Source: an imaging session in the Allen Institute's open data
# A licking neuron wired to the water spout

In this session, one neuron in a mouse's motor cortex was given control of a water spout. The brighter its calcium signal, the faster the spout slid toward the mouth. The neuron turned out to have another occupation: it burst whenever the mouse licked, with or without water.

That tied cause and effect into a loop. The cell moved the spout, and the approaching spout appeared to recruit the cell. The mouse earned water on 94 of 109 trials, which looks like mastery. Yet the cell was most active while the mouse drank, after the trial was won, and it did not increase its output when the task got harder. Its clearest change was a loss: a sharp burst at the moment the spout was taken away, which grew rare as the session went on and that moment became predictable.

## The circuit and the task

The cells lay 150 micrometres deep in primary motor cortex, probably in the upper part of layer 2/3. This layer combines sensory input with signals about ongoing action and feeds the deeper neurons that project out of the cortex. Individual motor cortex neurons can be trained with reward, as has been known since Fetz's monkey experiments of 1969. The attraction of the method is that the experimenter knows exactly which cell earns the reward.

The mouse was a three-month-old male, four days into water restriction and so probably early in training. Its line carries the gene-editing enzyme Cas9, but the records name no edited gene, calcium indicator or cell type. Thirty-seven hand-picked cells were imaged 58 times a second, for 104 seconds at rest and then for 20 minutes of the task.

Each trial began with a tone and with the spout drawn back 7 mm. The chosen neuron, called the conditioned cell, had ten seconds to bring it in. A lick after arrival released water. Three seconds later, provided the cell had fallen quiet, the spout withdrew for the next trial. The gain, meaning spout speed per unit of fluorescence, was cut to 63% of its starting value at trial 14 and to 37% at trial 26.

Activity is given below as percent brightening over a cell's baseline. A burst is a brightening of more than 35%, and presumably reflects a group of spikes. All measurements come from this one session in one mouse.

## The conditioned cell follows licking, with or without water

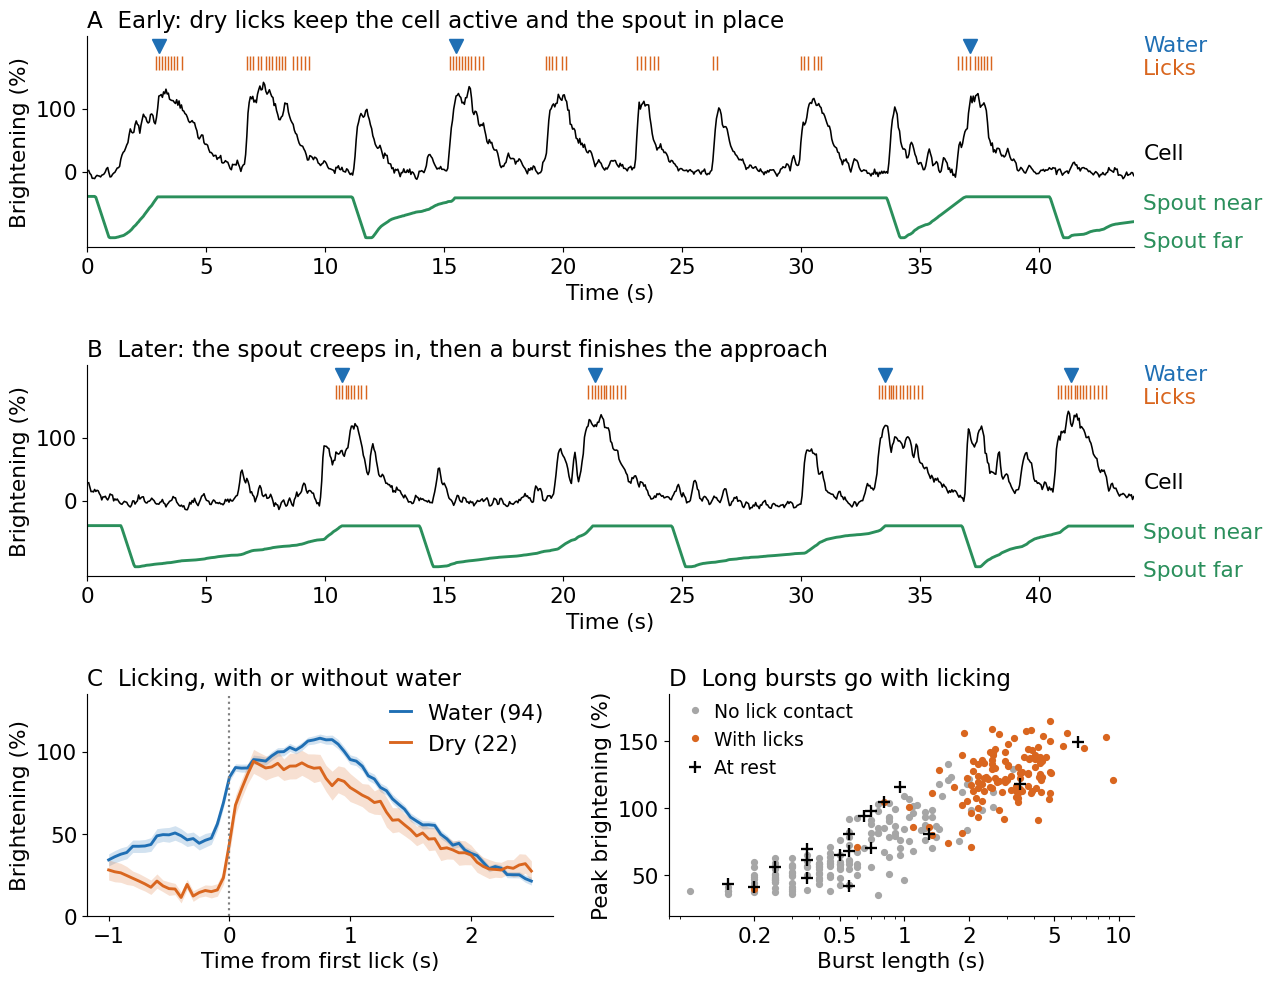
The conditioned cell brightened by more than half in 115 of the 116 bouts that contained at least three licks. Its rise was abrupt. When it started from quiet, it was halfway up within about 50 milliseconds of the tongue first touching the spout. The tongue must start moving before it touches, so this timing fits either a motor command or sensation from the mouth.

Water made little difference (panel C). Just after the first lick, the cell was 97% above baseline in 94 rewarded bouts and 90% above in 22 dry ones. Ten dry bouts that came more than six seconds after the last drop still gave 93%. Lick times predicted half of the cell's variance in held-out stretches of the session, and adding the times of water delivery improved nothing. Brain movement cannot explain the response: a sideways shift of the size that accompanied licking changed this cell's brightness by only about 6%.

The bursts fell into two overlapping groups (panel D). The 118 that included licks typically lasted 3 seconds and peaked at 123%. The 163 with no tongue contact, nearly all with the spout out of reach, typically lasted half a second and peaked at 60%. Bursts with licks made up 82% of all burst signal.

The likely explanation is that the cell belongs to a network for mouth movement. In other mice, the tongue and jaw region of motor cortex receives input from the matching sensory cortex, and its neurons encode the direction of licking (Mayrhofer and colleagues, Neuron, 2019). Whether this field lay in that region is unknown. The brief bursts may be jaw movements or licks into the air, which the contact sensor would miss. The cell could also be following a paw or posture movement that accompanies licking.

## Early on, a strict rule let the cell stall its own task

After a reward, the spout withdrew only when the conditioned cell was quiet, which is an awkward rule for a licking cell. A spout within reach invited a lick, the lick came with a burst, and the burst kept the spout within reach. Panel A above shows one such episode, with four dry bouts and four full-sized bursts in a row.

After 11 of the first 25 rewards, withdrawal was delayed by more than two seconds, once by 18 seconds. Eight of those delays contained extra licking. Such delays followed only 3 of the remaining 69 rewards.

This improvement came almost entirely from the apparatus, because lowering the gain also loosened the definition of quiet. At first the cell had to stay within about 5% of baseline, less than the noise in its signal. By the end it was allowed about 40%, a rule under which only 1 of the first 25 withdrawals would have been so delayed.

The mouse did change as well. In a fixed window of about three seconds after water, when the spout was always within reach, a second bout followed 7 of the first 25 rewards and only 5 of the later 69. Either fading thirst or learning that second helpings never come could account for that.

## The spout seems to move the cell as well

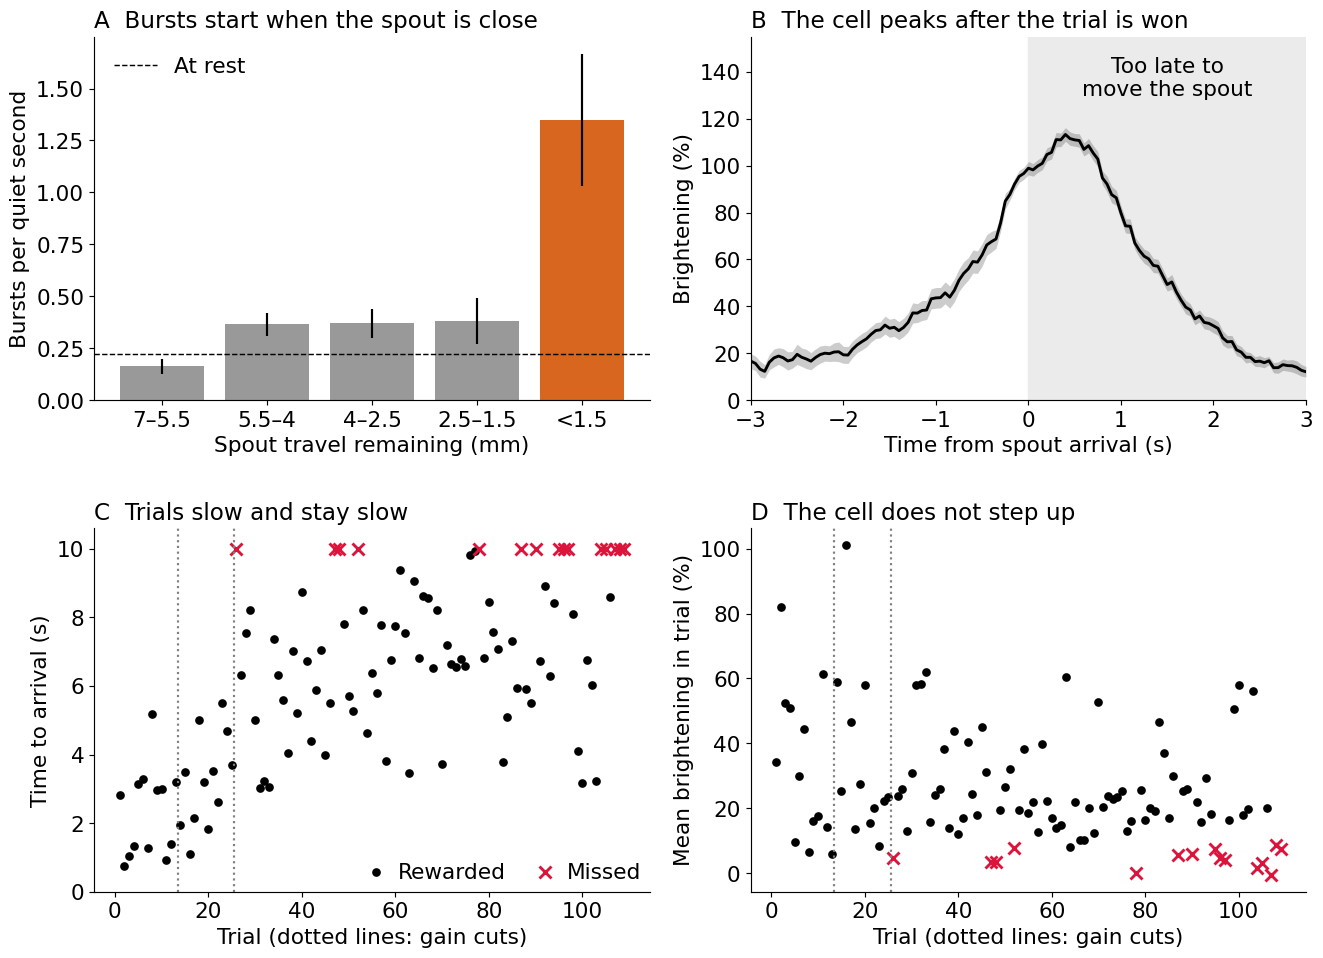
The spout did not need bursts in order to move. The cell's baseline fluorescence sat about 17% above the level at which movement began, so the spout crept forward even while the cell was quiet. At the final gain, baseline alone supplied 36% of the travel on a typical successful trial. Given the full ten seconds it would have covered about 4 of the 7 mm, so some bursts were still necessary.

Those bursts depended on where the spout was (panel A). With the spout far away, the quiet cell started 0.16 bursts per second, close to its resting rate of 0.22. This leaves out the first second after the tone, which raises the figure to 0.30. Through the middle of the approach it started about 0.37 per second. Over the last 1.5 mm the rate jumped to 1.35.

Distance and elapsed time go together, so the cell might simply have been tracking the wait. But counting only moments more than four seconds into a trial, a close spout still raised the burst rate 3.4-fold (95% interval 2.0 to 6.0). This rests on 17 bursts near the spout, and distance added only modestly to elapsed time in predicting held-out trials.

The end of the approach was stereotyped. On 67 of the 69 successes at the final gain, the tongue touched the spout before it had arrived, typically with 0.8 mm and a quarter of a second to go. The cell was bursting at all 69 arrivals. Much of that is automatic, since bursts move the spout: trials simulated from random starting times ended during a burst 79% of the time. The cell's average signal peaked 0.4 seconds after arrival, when it could no longer help (panel B).

The probable mechanism is positive feedback through the animal. Creep and occasional bursts bring the spout close. The mouse senses it and reaches with its tongue, and the accompanying burst pulls the spout the rest of the way. But only about a third of the finishing bursts began within the last 1.5 mm. The typical one began 2.5 mm out, 0.7 seconds before the tongue touched. About half of the travel came from bursts before any tongue contact, and what the mouse was doing during those is unknown.

## A harder task did not make the cell work harder

Had reward been strengthening this cell's drive, trials should have slowed after each cut in gain and then recovered. They slowed and stayed slow (panel C above). Counting misses as ten seconds, the median trial took 2.8 seconds at the first gain, 3.3 at the second and 6.9 at the last. Across three successive blocks of 28 trials at the last gain, it took 6.3, 7.0 and 7.7 seconds, with 24, 27 and 18 successes.

Averaged over all time spent in trials, the cell's brightening was 25% in the first 25 trials, then 22%, 19% and 16% in those three blocks. The decline came largely from missed trials, in which the cell burst little (panel D). Over the first three seconds of a trial, activity was flat across the blocks, at 15%, 14% and 16%. None of the other 36 cells showed a reliable increase either.

Nor did the cell save its activity for the trials. It averaged 19% during them and 43% between them. The excess came from drinking: away from licks, the figures were 15% and 18%. The start of a trial did bring a small response, about 19% when there was no burst just beforehand, and that response did not grow.

One result leans the other way. The cell's resting activity, fed into the same spout rule, would have won about 60% of the hardest trials (38 to 75%, depending on how its baseline is matched). The real figure was 82%. The task may therefore have engaged the cell, though 104 seconds of rest is too little to be sure. Anticipatory mouth movement would be enough to explain the gap, as would a strategy learned on an earlier day.

The last three misses had an additional cause. The cell's baseline dropped by about a fifth, while most neighbours changed by a few percent, and the spout lost most of its creep. A fall in steady firing or a small change of focus could each have done this.

My interpretation is that the arrangement gave the circuit little reason to change. Even at the lowest gain the cell won four trials in five, and thirst was presumably fading. Sixteen minutes at that gain is also short, and says nothing about learning across days.

## A burst at the departing spout grows rare

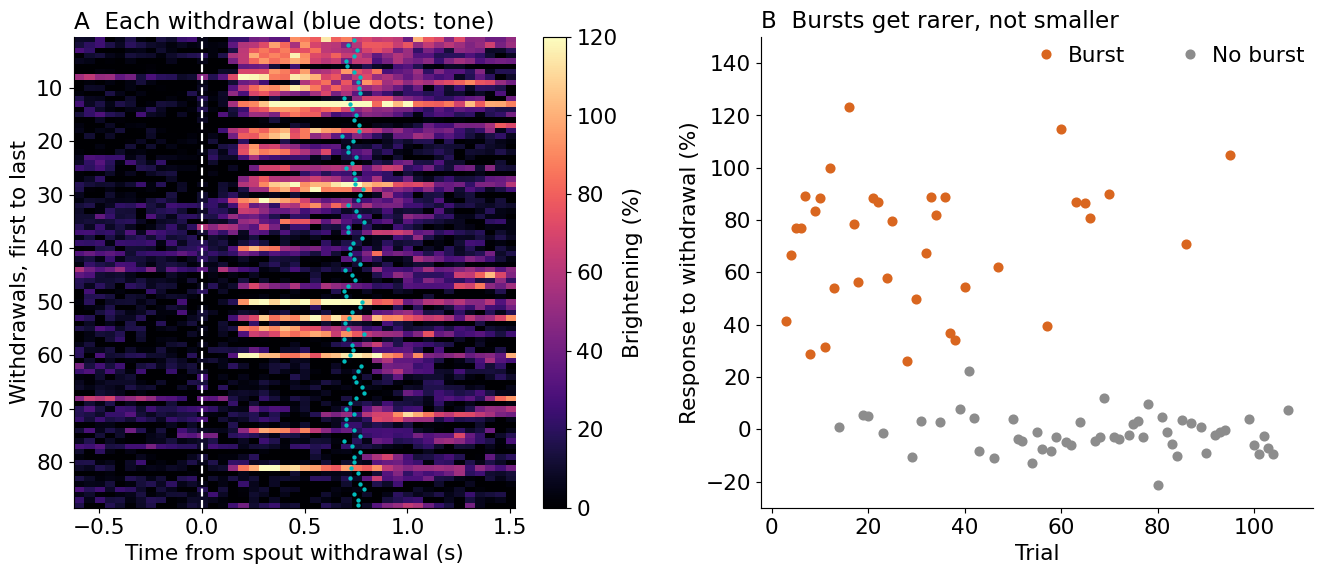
The conditioned cell had a second trigger. When the spout began to withdraw, about 0.7 seconds before the tone, the cell often burst, reaching half height in 0.19 seconds (panel A). No lick touched the spout at these times, and the size of the response was unrelated to sideways brain movement.

The response was close to all-or-none. Of 88 withdrawals that followed a reward and found the cell quiet, 36 produced a rise of more than 25%, averaging about 70%. The rest produced essentially nothing. At other quiet moments, such a rise occurred about one time in seven.

Over the session these bursts became rare (panel B). They followed 18 of 22 withdrawals in the first 25 trials, 10 of 21 in the next 28 trials, and 8 of 45 thereafter. The surviving bursts were as large as ever, 84% late against 73% early. The licking response also held steady, at 96% late against 92% early, so neither a tiring cell nor a fading indicator explains the loss. A neighbouring cell shared the withdrawal response and lost it too, falling from 10% to 2%.

The event itself changed, however. Under the strict early rule, withdrawals came after variable waits, whereas later ones came almost like clockwork. The cell burst at 19 of 24 delayed withdrawals and only 17 of 64 punctual ones, and the wait predicted a burst about as well as time in the session did. Among punctual withdrawals a smaller, statistically marginal decline remained, from 8 of 21 through trial 53 to 9 of 43 afterwards. The loss may therefore reflect a more predictable spout or a less eager mouse, with no change in this circuit.

Full-sized responses that become less frequent look like an action that is either launched or withheld. My guess is that the mouse made a grab for a spout that left unexpectedly, although a startle at its movement would look the same. The bursts earned nothing: at the final gain, trials that followed one took 6.9 seconds and the others 6.7.

## The cell's partners were in place before the task

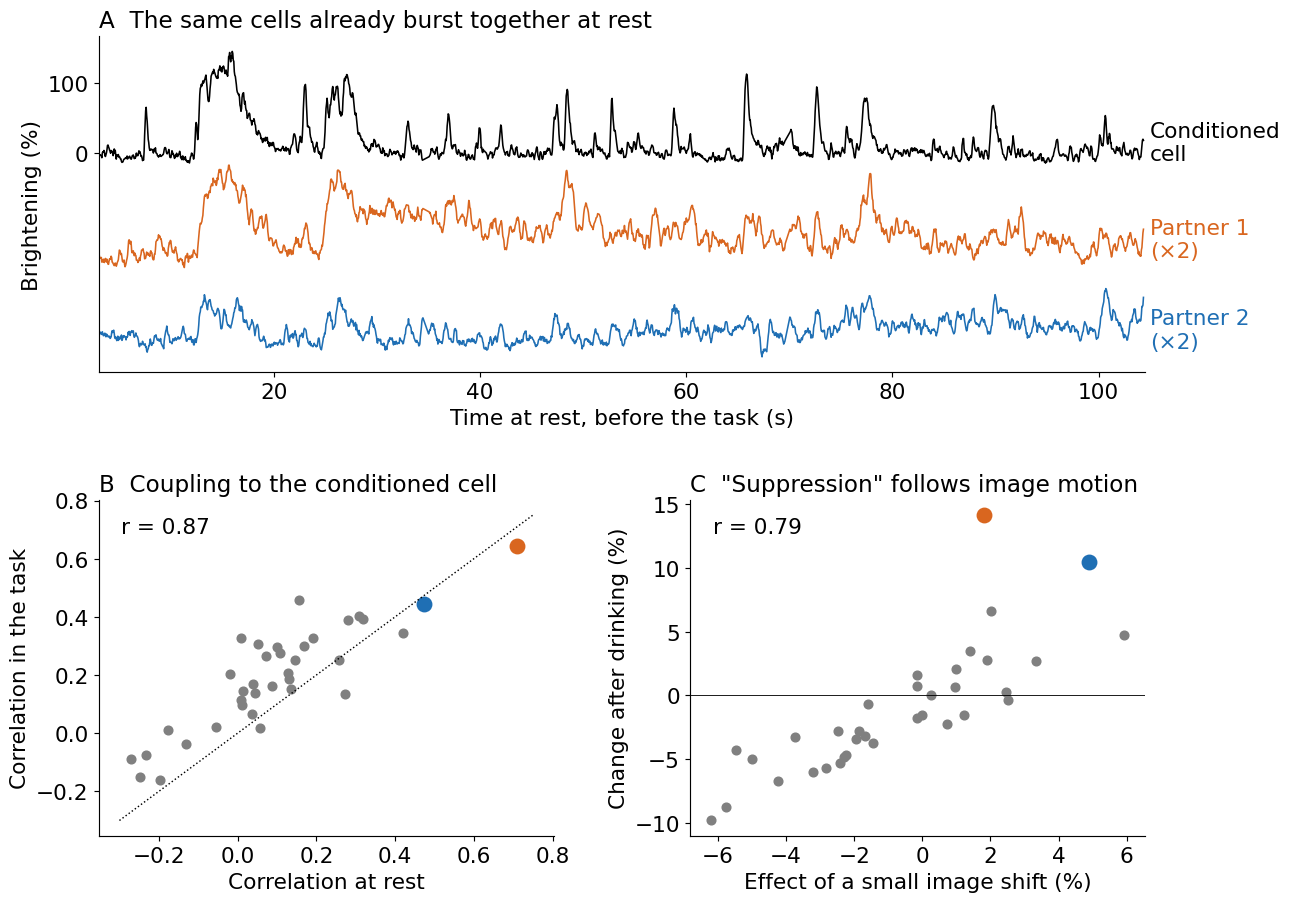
No neighbour came close to the conditioned cell's licking response. With sideways image motion discounted, it rose by 89% in the first second of a rewarded bout, measured from a few seconds earlier. Its closest partner rose by 20%, two other cells by about 10%, and only 9 of the 36 by more than 5%. The experimenter chose these cells, so this is no census of the layer, and the smaller responses may include light from surrounding fibres.

The grouping already existed at rest (panel A). The conditioned cell burst 18 times in 104 seconds. Sixteen bursts were brief, but two lasted about 3.5 and 6.5 seconds and were as large as its later licking bursts. Licking was not recorded at rest, so these may well have been bouts of mouth movement or grooming.

The closest partner correlated with the conditioned cell at 0.71 at rest and 0.64 during the task, with no steady change as trials went by. A second partner, the one that shared the withdrawal response, correlated at 0.47 and 0.44. Across all 36 neighbours, coupling at rest predicted coupling in the task with a correlation of 0.87 (panel B). Shifting the resting traces out of register never gave more than 0.61. Leaving out the opening stretch with the two long bursts lowered the match to 0.66, and the closest partner's resting correlation to 0.41.

The partners do not appear to be the same cell measured twice. They shared no frame-to-frame noise with it, and the closest partner sometimes stayed bright for seconds after the conditioned cell fell silent.

Most weakly coupled neighbours were somewhat more correlated during the task, as repeated shared movements would predict, but their ranking was largely preserved. Common input is the simplest explanation, and correlation cannot show direct connections. Such standing patterns matter in monkeys, which master a brain-computer interface quickly when it asks for activity their cortex already produces (Sadtler and colleagues, as discussed by Wärnberg and Kumar, PLoS Computational Biology, 2019).

## Little of the apparent suppression survives

Toward the end of a drink, 16 of the 36 neighbours dimmed reliably, by 5% on average. It would be natural to read this as the licking network inhibiting the cells around it. Most of it was movement. Licking displaced the brain by a few micrometres, and the microscope's tracking caught up only once a second. How a cell's brightness responded to an image shift, measured away from any licking, predicted its change after drinking with a correlation of 0.79 (panel C above). Discounting that effect shrank the average dimming to under 2%.

What remained was shallow and nearly universal. Two to three seconds after licking began, 33 of the 36 neighbours were below their earlier level, typically by 2%. This could be a brief lull in the local network. It could equally be widening blood vessels absorbing light, which can produce signals comparable to neural ones in this kind of imaging (Yogesh and colleagues, eLife, 2025). Six cells also dimmed by 2 to 4% during the licking itself, too little to separate from a change in focus. The session offers no firm evidence of cells being selectively inhibited.

A similar doubt hangs over six other cells that rose and fell together in slow swings of about 20%. They correlated with one another at 0.68 in the task and 0.61 at rest, against 0.15 for a typical pair. They were only loosely tied to the conditioned cell and did not reliably predict trial length. They may report arousal or posture, but they also partly tracked the position of the image. No running or pupil measurements were available to decide.

## What this session suggests

This neuron was handed control of a device and seems to have kept the inputs it already had. It was tied to licking, and the device was the very thing the mouse licked. Its bursts at the approaching, waiting and departing spout can all be read as one behaviour, an attempt to reach the water. Over twenty minutes the useful bursts grew no stronger. The face was filmed, and that film, unavailable here, would test this reading directly. So would moving the spout toward the mouse independently of the cell.

